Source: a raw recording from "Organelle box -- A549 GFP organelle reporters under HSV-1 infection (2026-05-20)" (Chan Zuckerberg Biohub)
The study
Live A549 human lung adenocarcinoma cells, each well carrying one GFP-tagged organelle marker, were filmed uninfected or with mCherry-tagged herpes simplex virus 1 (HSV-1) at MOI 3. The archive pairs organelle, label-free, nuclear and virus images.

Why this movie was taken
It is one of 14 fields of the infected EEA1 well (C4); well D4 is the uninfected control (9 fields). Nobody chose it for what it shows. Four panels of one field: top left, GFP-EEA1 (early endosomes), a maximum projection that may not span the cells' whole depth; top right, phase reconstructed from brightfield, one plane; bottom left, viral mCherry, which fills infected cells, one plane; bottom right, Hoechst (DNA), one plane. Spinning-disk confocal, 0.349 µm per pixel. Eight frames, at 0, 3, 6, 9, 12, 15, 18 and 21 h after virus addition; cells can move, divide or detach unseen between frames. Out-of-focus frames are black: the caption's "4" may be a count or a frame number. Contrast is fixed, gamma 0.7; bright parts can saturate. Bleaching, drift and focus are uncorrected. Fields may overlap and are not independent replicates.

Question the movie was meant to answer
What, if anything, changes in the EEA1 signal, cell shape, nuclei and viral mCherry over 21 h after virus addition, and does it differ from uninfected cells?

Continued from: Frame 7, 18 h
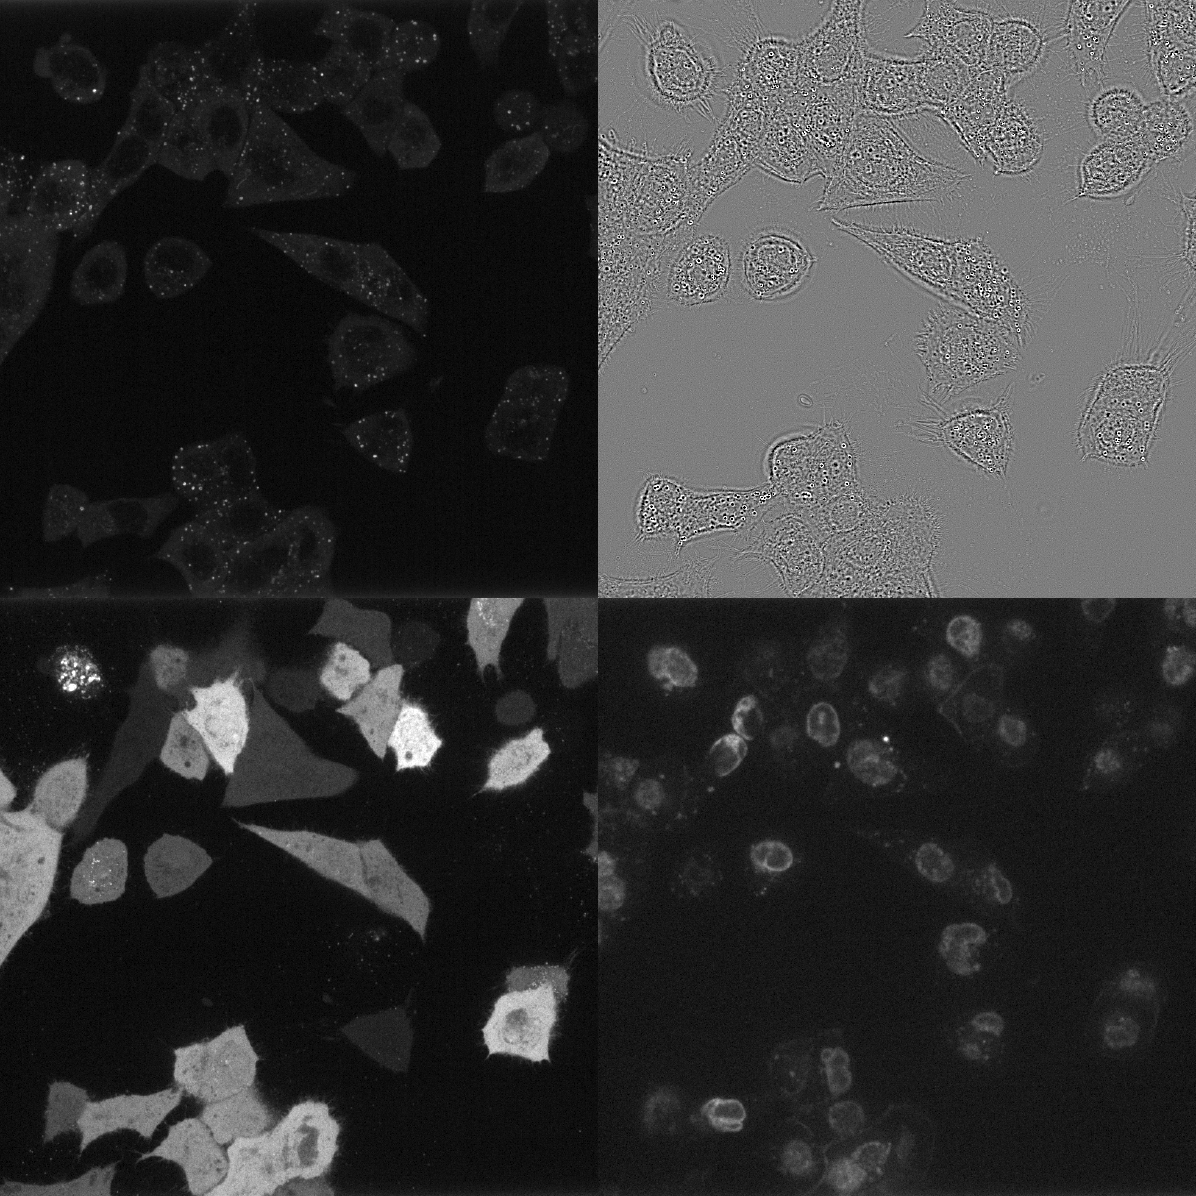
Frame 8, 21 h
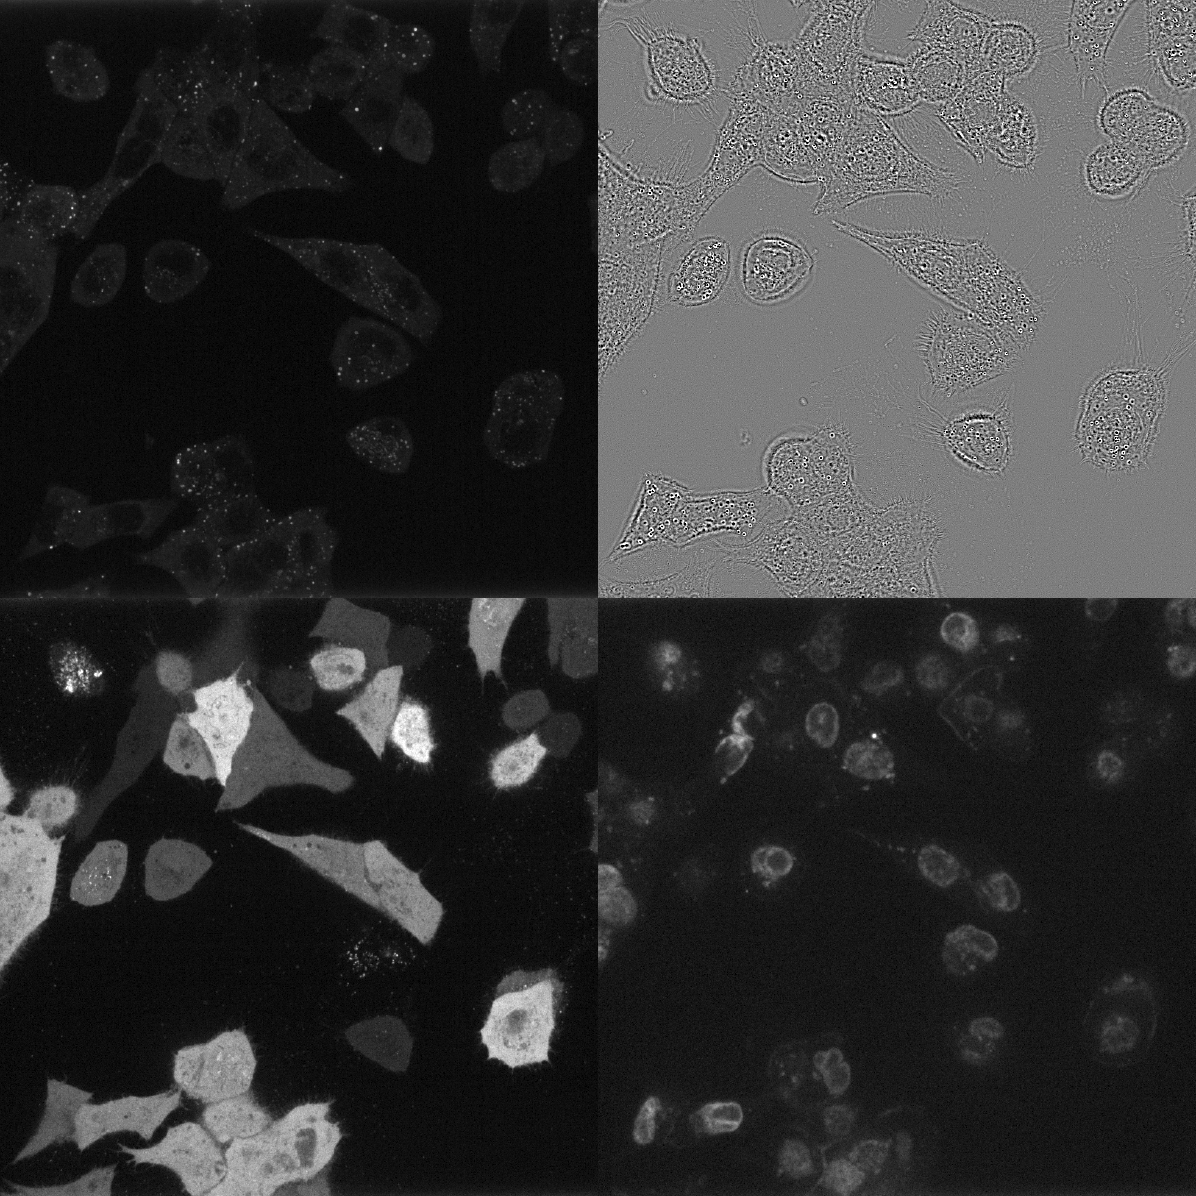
Infection is still recruiting cells at 21 h, while the brightest cells persist without obvious lysis. A round upper-right cell turns clearly mCherry-positive beside two already positive neighbours, which fits local spread but could also be slow primary infection. mCherry specks in the cell-free gaps are denser again, consistent with released virus or debris, though single specks cannot be identified. The lower-left cell brightens as it extends a point, and its nucleus now shows a sharp Hoechst rim.

The speckled cell gains mCherry granules around its nucleus, and EEA1 puncta remain. It is probably internalising virus or debris into endosomes or lysosomes. Its diffuse mCherry is very weak, partly blur from the granules, but low-level expression of its own cannot be excluded, because its nucleus now looks partly rimmed.

The weakly positive cell below it contracts from a triangle to an oval, leaving retraction fibres. Its few large EEA1 puncta give way to many small, dim ones crowded together, so its endosomes may have fragmented or simply been repositioned. The cell below the upper sheet, spreading at 18 h, now draws in its margin.

EEA1 puncta are sparse or dim across much of the upper sheet but persist in strongly positive lower cells. The field averages 2.2 per 100 µm², against 8–9 in uninfected fields, where the sheet has kept growing and puncta stay bright. The loss therefore goes with the infected well, but infection does not uniformly erase EEA1-positive endosomes.

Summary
HSV-1 delivers its genome to the nucleus, where viral genes are expressed and DNA is copied. Here a nearly continuous A549 sheet with abundant EEA1-positive early endosomes (0 h) became scattered islands of infected cells. Viral mCherry was clear in two cells and traceable in two more at 3 h, clear in about a dozen at 6 h and in most by 12 h; new positives still appeared at 18–21 h. Slow primary infections and spread from neighbours could both supply these late cells. mCherry specks collected in the cell-free gaps from 15 h, perhaps released virus or debris.

Retraction was already widespread at 3 h, often before detectable mCherry. Host shutoff reduces integrin-adhesion components in infected fibroblasts by 8 h (PMC7925104), which could weaken attachment later, but was not tested here. Later, some cells rounded while others respread, and the brightest persisted without obvious lysis. From 6 h, and most clearly at 12 h, nuclei showed Hoechst rims around dim centres. This fits viral replication compartments displacing host chromatin (PMC6832731), although no viral DNA marker was imaged.

EEA1 puncta fell from 7.7 to 2.2 per 100 µm² of cell and became dimmer, but not in step with mCherry: several strongly positive lower cells kept puncta to 21 h. The diffuse pool did not rise to match, so release from membranes alone does not explain the loss; reduced EEA1 supply through host shutoff may contribute.

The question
The movie, read beside four uninfected fields of well D4, answers most of it. Viral expression starts asynchronously and rises; uninfected fields show no mCherry. Infected cells retract and cover falls from about 76% of the field to 46–48% by 12–21 h, whereas uninfected cover rises (for example 67% to 88%), with mitotic figures and more nuclei. No mitotic figure is evident in the infected frames. Rimmed nuclei are a feature of the infected field; uninfected nuclei stay textured. Overall Hoechst dimming occurs in both wells and is not evidence of infection.

The EEA1 loss also differs: uninfected puncta stay at 7.3–9.5 per 100 µm² throughout and remain bright, so bleaching cannot explain the infected decline. Focus and changed cell height may still contribute. One well was compared with one well, and overlapping fields are not replicates, so a well effect is not excluded. The mechanism is unresolved.

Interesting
1. The upper-left round cell blebbed at 6 h before any mCherry was detectable, then held mCherry granules over a weak diffuse signal, with a sharp Hoechst rim at 12 h. Diffuse mCherry in its blebs favours its own infection, with aggregated viral protein, over engulfed debris alone. The pattern is clear but its meaning uncertain. LAMP1, ICP4 and ICP8 staining would distinguish lysosomal uptake from viral replication.

2. Early onset predicted final mCherry only loosely. The right-hand cell, at trace level by 3 h, was among the brightest at 21 h, yet the gap-edge cell, clearer at 3 h, stayed moderate and was overtaken by the lower spindle cell, first traceable at 12 h. Cells may differ in genome dose or in restricting viral expression. I am moderately confident, given one optical plane. Single-cell tracking in volumes with viral genome counting would test this.

3. Faint Hoechst-channel outlines follow the margins of some strongly positive cells at 15–21 h, such as the bright right-hand pair; none were evident in an uninfected field at the same contrast. They could reflect dye in altered membranes, surface-associated DNA or autofluorescence. Confidence in any cause is low. Unstained infected controls, DNase treatment and a membrane dye would separate these.

